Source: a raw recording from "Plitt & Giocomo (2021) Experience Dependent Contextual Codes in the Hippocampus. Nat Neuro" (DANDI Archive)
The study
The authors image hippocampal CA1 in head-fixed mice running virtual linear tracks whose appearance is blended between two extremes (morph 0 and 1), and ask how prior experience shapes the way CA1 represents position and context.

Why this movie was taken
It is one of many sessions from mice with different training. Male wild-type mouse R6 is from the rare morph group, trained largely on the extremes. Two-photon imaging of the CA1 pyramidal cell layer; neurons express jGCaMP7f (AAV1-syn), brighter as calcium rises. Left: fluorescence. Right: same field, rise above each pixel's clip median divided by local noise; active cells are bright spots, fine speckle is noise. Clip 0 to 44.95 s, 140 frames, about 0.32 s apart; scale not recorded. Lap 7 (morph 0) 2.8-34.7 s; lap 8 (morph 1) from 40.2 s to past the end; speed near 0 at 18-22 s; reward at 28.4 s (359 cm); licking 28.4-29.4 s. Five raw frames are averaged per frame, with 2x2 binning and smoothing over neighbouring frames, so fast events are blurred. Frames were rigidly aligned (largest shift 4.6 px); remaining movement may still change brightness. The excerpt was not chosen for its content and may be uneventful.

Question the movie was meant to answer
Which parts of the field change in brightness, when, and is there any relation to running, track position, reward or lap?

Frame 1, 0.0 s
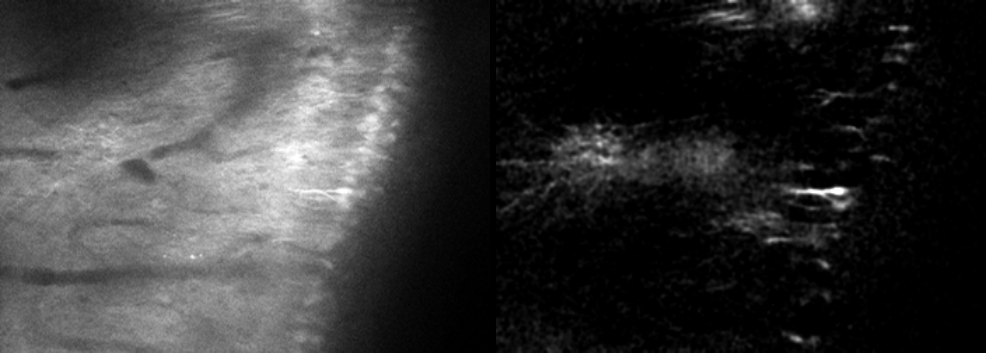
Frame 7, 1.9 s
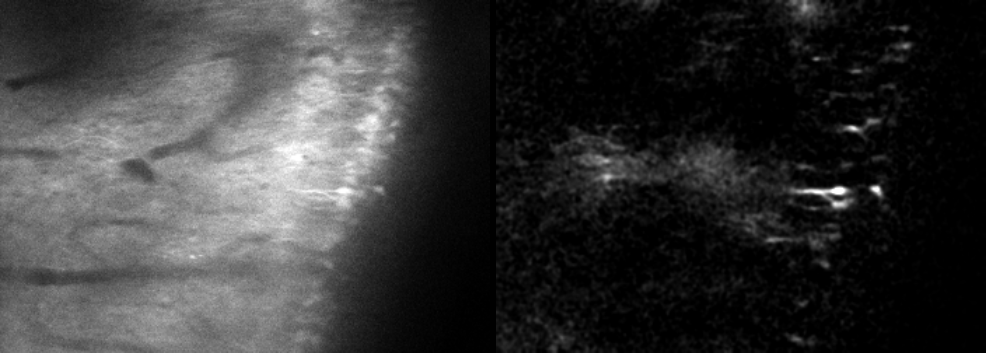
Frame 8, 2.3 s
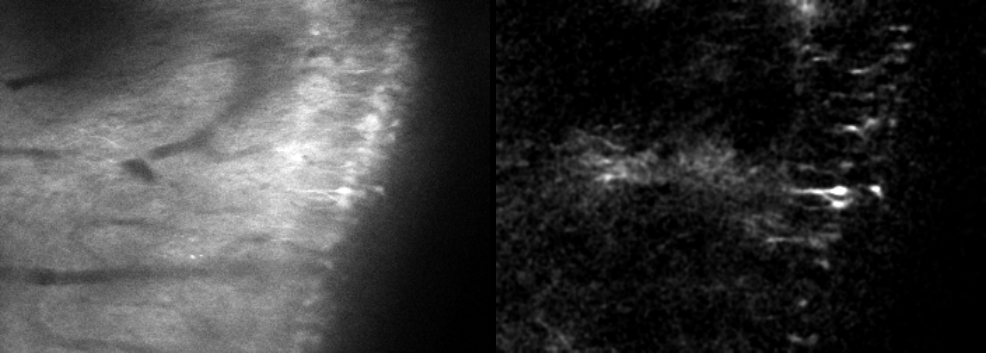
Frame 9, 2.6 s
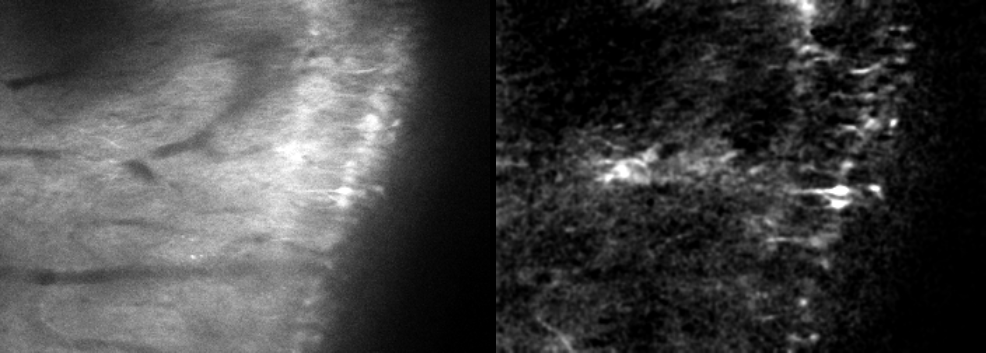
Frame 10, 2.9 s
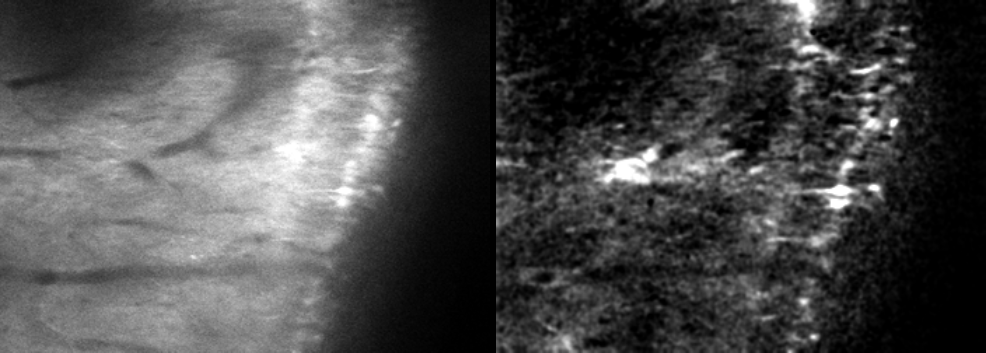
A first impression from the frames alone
A confined neuropil calcium band travels parallel to the border through running, stop and reward. Seen: a band about an eighth of the field's length wide moves from strip to strip at roughly 1.3% of that length per second, while tissue texture and vessel outlines stay largely stable after the 2.3-3.9 s movement. It advances during the recorded stop, and its reward-time flare begins before reward. Known: slow, confined calcium 'microwaves' are reported in CA1 after synapsin-driven AAV expression of GCaMPs (PMC11265795), and this mouse received AAV1-syn-jGCaMP7f. Inference: this is probably an expression-related wave in deposited place-coding data, and a fixed region of interest would read its passage as a broad place-field-like transient.

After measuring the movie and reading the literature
Columns of hippocampal fibres light up in turn
In one 45-second clip from one running mouse, narrow columns of nerve-fibre tissue in the hippocampus lit up one after another, which may be a known slow-wave side effect of the calcium sensor, but true travel and that cause are not proven.

The boldest claim, one band travelling for 30 s, does not survive as stated. Of 11 neuropil flares detected in the whole kymograph, 6 lie on the reader's line, and position against time over all 11 shows no order (rho 0.10, p 0.78). At 4-10 s, where drift looked best, two stationary strips cross-fading fit as well as a moving profile, and a synthetic control shows that the test cannot separate them.

What is seen is still unusual. In the fibre sheet beside the cell row, columns perpendicular to that row brighten by 7-16% for several seconds each. They are about an eighth of the field wide and have two lobes that rise almost together; the deeper one resolves into fine processes. They appear at y 160, 139, 111, 86/68 and 20 over 29 s, giving the average of 4.9 pixels per second that the reader reported. Within two of five flares the slope is reversed. During the stop one strip fades and another lights up; nothing is left at 24-26 s. The last flare starts about 1.5 s before the only reward, so reward did not trigger it.

Processing is unlikely to have made the strips: they are in the fluorescence panel, and local shifts are 0.6 pixel or less. Five-frame averaging and smoothing over neighbouring frames could blur separate flares into apparent drift, but cannot place them at different sites. Dividing by each pixel's clip median sets the baseline and could understate long-lasting strips. The excerpt is 700 of 31,754 raw frames, so an ordered run could be a lucky window.

The nearest known paper opened is PMC11265795 on CA1 microwaves after synapsin-AAV indicators. Construct class, confinement and apparent speed agree (about 9.5 um/s on a borrowed scale). Width (88 um against 200-300 um), stepping, simultaneous columns and the lack of a demonstrated somatic sweep do not. Titre and time since injection are not recoverable.

I put an expression-related microwave at 0.45 and separate columns flaring in chance order at 0.4. Place-locking is less likely: the first strip precedes the lap and the same stretch of the next lap shows no band, though that lap had the other morph. The count is 1 of 1 syn-jGCaMP7f movie and 0 of 5 others, which differ in construct and plane. The source paper could not be opened. A whole-session kymograph of this mouse would decide between the two leading readings.

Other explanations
1. Separate dendritic or axonal columns flaring in an order that happens to look like travel; probability 0.4. For: 5 of 11 flares off the line, rho 0.10 over all 11, two stationary strips fit as well as drift at 4.2-10.5 s, gap at 24-26 s and reversed slopes. Against: the 6 on-line flares include 5 of the 6 strongest after the y 16 flare at time 0 is counted as off-line, and their order is close to monotonic.

2. Place- or task-locked neuropil; probability 0.1. For: strip and track position both advance in lap 7. Against: the first strip is active before the lap; at 62-134 cm patches B and C are 0.055 and 0.080 in lap 7 and -0.007 and 0.002 in lap 8. This is 1 lap against part of 1 lap of the other morph, so it cannot exclude a morph-specific place signal. PMC12933062 finds no topography of CA1 place fields.

3. Motion, focus or display artefact; probability 0.03. It explains the field-wide flash at about 2.3-3.6 s, not the strips: shifts 0.6 px or less, texture stable.

4. Seizure or spreading depolarisation; probability 0.02. Against: 7-16% local amplitude while the mouse runs and takes reward. No field potential was available.

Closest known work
Nearest: PMC11265795 (opened), microwaves in CA1/CA3 after syn-AAV GCaMP6/7 or R-CaMP. Same: indicator class, CA1, slow, confined, plateau-like signal with neuropil involvement. Different: here the columns are narrower on a borrowed scale, stepped, several at once, and neither continuous travel nor somatic recruitment is shown. What is left as new is only a candidate example in a deposited virtual-navigation recording.
PMC12229899 (opened): same laboratory, same construct; used for scale and titre; passages read do not mention waves.
PMC12933062 (opened in part): no topography of CA1 place fields.
PMC5784157 (abstract only): slow moving source in epileptic hippocampus in vitro; different preparation.

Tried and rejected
Line-integral search as proof of travel: one of eight nulls exceeded it. All-flare order: not significant. Drift against cross-fade: not separable, shown also by synthetic cases. Soma-band offset: 0.22 at 50 px, below the family-wise null of 0.27. Somatic order: p 0.12 with 7 ROIs (y<200), p 0.65 with 9. Running speed: no relation. Weeks since injection: unusable dates. The five other movies as a clean construct control: confounded by optical plane.

